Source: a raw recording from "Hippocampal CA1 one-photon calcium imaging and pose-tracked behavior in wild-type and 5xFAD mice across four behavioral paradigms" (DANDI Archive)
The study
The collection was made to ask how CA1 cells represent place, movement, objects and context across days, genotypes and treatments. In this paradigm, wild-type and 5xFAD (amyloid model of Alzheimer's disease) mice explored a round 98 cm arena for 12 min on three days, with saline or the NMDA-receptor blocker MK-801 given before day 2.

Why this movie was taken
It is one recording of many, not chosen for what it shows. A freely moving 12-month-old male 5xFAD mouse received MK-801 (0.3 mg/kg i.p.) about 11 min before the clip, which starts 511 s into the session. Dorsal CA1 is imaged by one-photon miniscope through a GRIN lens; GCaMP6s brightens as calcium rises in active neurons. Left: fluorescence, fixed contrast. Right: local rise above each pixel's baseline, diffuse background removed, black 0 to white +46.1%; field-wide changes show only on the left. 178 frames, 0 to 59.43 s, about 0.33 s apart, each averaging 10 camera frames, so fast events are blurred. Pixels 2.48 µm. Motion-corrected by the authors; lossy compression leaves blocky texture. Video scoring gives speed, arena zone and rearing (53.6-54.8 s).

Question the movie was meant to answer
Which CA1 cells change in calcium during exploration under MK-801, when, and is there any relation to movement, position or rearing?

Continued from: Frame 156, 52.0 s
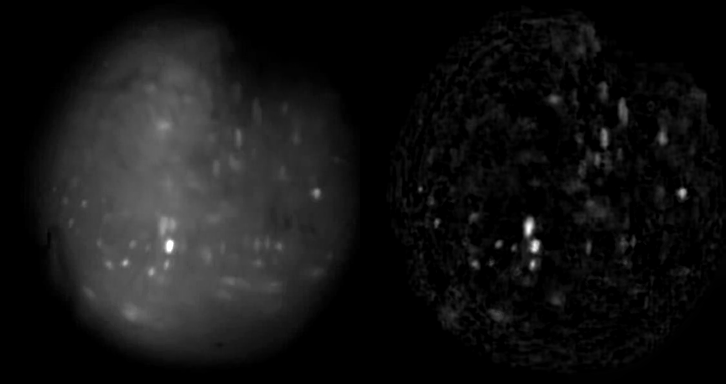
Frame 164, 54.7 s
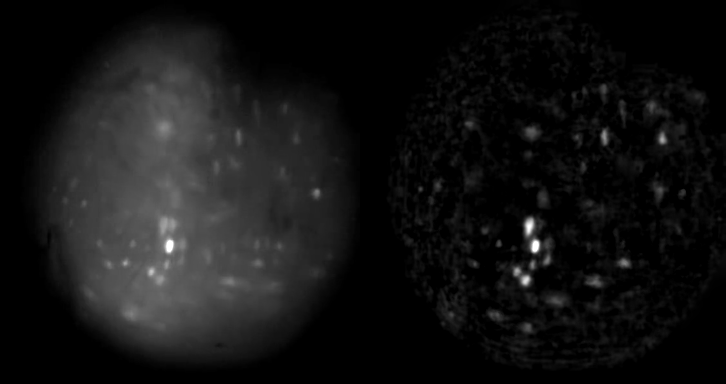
CA1 recruits a few new neurons during the scored rear (53.6–54.8 s), while the long-active edge neuron continues its slow fall. The decline started about 7 s before the rear and runs through it without a clear step, so it is not a response to rearing; the cell is still weakly raised at 54.7 s.

The raw-brightest neuron climbs to the top of the displayed range by 52.7–53.1 s and stays there with the elongated source above it, before the rear and during a run at about 12 cm/s, while the closer cell below fades. During the rear, a source in the row across the field appears at 53.7 s with the thin process above it that accompanied its earlier rises, probably its dendrite. Two neighbouring cells below the raw-brightest neuron are newly raised by 54.4 s and brighter at 54.7 s, when the broad low source that was bright at 31.6 s also begins to return. This timing would fit rearing-related input. However, the row source and the brighter of the two cells had each risen several times with no scored rear, so they are not rearing-specific, and the run just before is an equal candidate.

Broad patches also emerge by 54.7 s as the longest slender source higher up fades; head motion could shift focus and contribute, though it explains the compact cells' rise less well.

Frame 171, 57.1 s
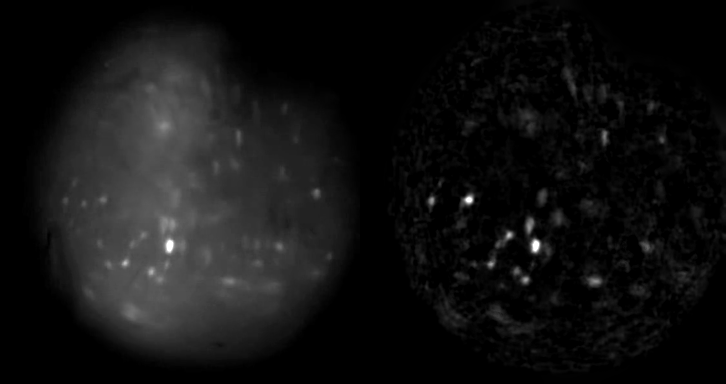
CA1 activity passes from the cells raised during the rear to a new set once the rear is over (it ends at 54.8 s). The source in the row across the field and the two cells below the raw-brightest neuron lose calcium over about 1–2 s, and the elongated source above fades too, consistent with slower firing. A brief rearing response would look like this, but similar rises and falls in the same cells came earlier without a rear, so ordinary turnover explains it equally well. The raw-brightest neuron dips briefly and stays high, and the broad low source remains moderately raised.

A small cell beside the elongated source rises from 55.1 s and strengthens by 55.7 s. A beaded diagonal band then extends from it to another cell by 56.7 s. The band could be a calcium-filled dendrite or axon, or dim cells in a line; the one-second sequence fits staggered firing. At the opposite edge, one neuron switches on from 55.7 s and is bright by 56.4 s, and a second follows by 57.1 s, both also brighter in raw fluorescence, so fresh spiking is likely.

Broad patches fade as raw background dims, from either less neuropil activity or a focus change. The long-active edge neuron completes its decline here, its local signal vanishing at about 55.4 s and its raw fluorescence nearing its pre-rise level by 57.1 s.

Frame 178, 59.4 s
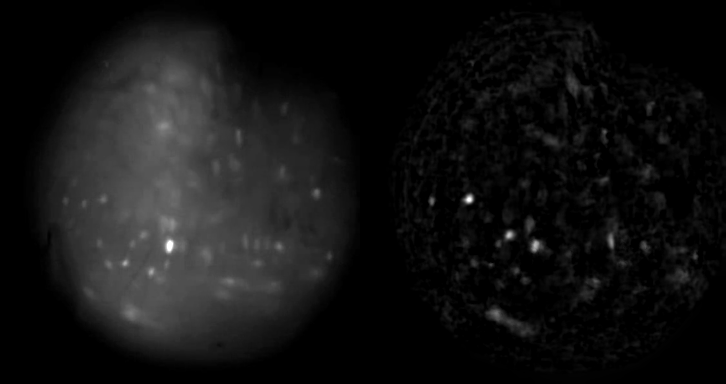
CA1 ends the clip still sparsely active, with some of the last recruited neurons losing calcium while others hold it. The raw-brightest neuron declines from about 57.4 s and levels off, still raised, after 58.4 s. One of the two cells below it refires at 57.4–58.1 s before both weaken, as do the elongated source above and a slender source higher up, consistent with slower firing and calcium clearance. In the beaded band, the lower end fades while the upper cell persists, which favours separate neurons over one continuous dendrite or axon. The opposite-edge pair also splits: one cell stays bright, probably through repeated spikes, as the other dims.

A slender neuron in the row across the field switches on by 58.1–58.4 s and remains raised. Broad low patches emerge then too, but fine vessel lines also sharpen in raw fluorescence, so a focus shift may contribute. The long-active edge neuron is back at the level it held just before its rise. The mouse moves off from the wall again at about 6 cm/s. Turnover therefore continues under MK-801, after the rear, without establishing a behavioural or drug effect.

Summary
CA1 pyramidal neurons combine CA3 and entorhinal input with local inhibition. Spiking opens calcium channels, and GCaMP6s reports this as a quick rise with a slower fall. A small, changing set of neurons was active at any time. At 0–7 s the neuron brightest in raw fluorescence and a group near one edge were active, then quietened. At 13.8–14.8 s a neuron at the opposite edge rose sharply, stayed on a nearly flat plateau to about 46 s, then declined slowly to baseline at about 55–57 s, probably through repeated spiking that tapered off. Around it, small groups came and went. Roughly 5–10 sources were raised at once before 20 s, about 17–21 from 26 to 38 s while the mouse was nearly still, then about 8 during a run at 40–42 s and 5 just after. The raw-brightest neuron rebounded at about 48 s and remained raised at the end. Neighbours often rose and fell separately, which argues for individual inputs over one shared wave and fits the finding that nearby CA1 place cells do not share firing locations (PMC12933062).

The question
The movie answers this partly. It shows which cells change and when: the edge neuron is at rest at 0.0 s, strongly raised at 20.8, 35.6 and 45.7 s, and at its pre-rise level at 59.4 s, while other cells turn over around it. Set against the scored behaviour, the edge neuron rose within 1 s of the mouse leaving the wall, but stayed high through 16 s of near stillness, a return to the wall and a 12 cm/s run, so neither zone nor speed explains it. More cells were raised during the still spell than while running, but the later slow period at 42–50 s had few, so the relation to speed is suggestive only. A row source and two cells below the raw-brightest neuron rose during the rear (53.7–54.7 s) and faded within 1–2 s after it. The row source and one of the two cells had also risen several times without a rear, so they are not rearing-specific. Exact position and head direction are not available. Activity persists under MK-801; in another CA1 study MK-801 lowered calcium signal and raised pairwise correlation (PMC11592077), but this clip has no pre-drug period, so no drug or 5xFAD effect can be claimed.

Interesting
1. One neuron stayed on its plateau for about 32 s, varying by about 2% in unclipped raw fluorescence, while the mouse covered about 1.2 m. Lingering in one small firing field is therefore unlikely. Intrinsic persistent firing, a saturated indicator or amyloid-related hyperactivity remain possible; CA1 hyperactivity is reported in 5xFAD slices (PMC8204558). An uninjected wild-type recording also held sources raised for about 25 s, though with clear fluctuations, so duration alone is not a disease sign. The long rise is certain; its cause is not. Test: full-rate traces aligned with position, the same cell across days with and without MK-801, and plaque staining afterward.

2. Neurons recurred with alternating partners. The raw-brightest neuron rose with its nearest lower neighbour at 26.9 and 49.7–50.7 s, and with a farther cluster cell at about 14, 48 and near 54 s, yet stayed silent when that cell rose at 37 s. This suggests flexible shared input; confidence is moderate for the pattern, low for its meaning. Test: compare pairwise correlations over the full session with time-shuffled traces.

3. Fine processes may be visible. One row neuron rose at 7.7, 37.3 and 53.7 s with the same thin line above it, probably its dendrite (moderate confidence). A broad source and its irregular flank rose together twice (33 and 37 s), and the flank faded first both times; it may be a dendrite, a second cell or a focus effect (low confidence). Test: two-photon imaging with a structural label.

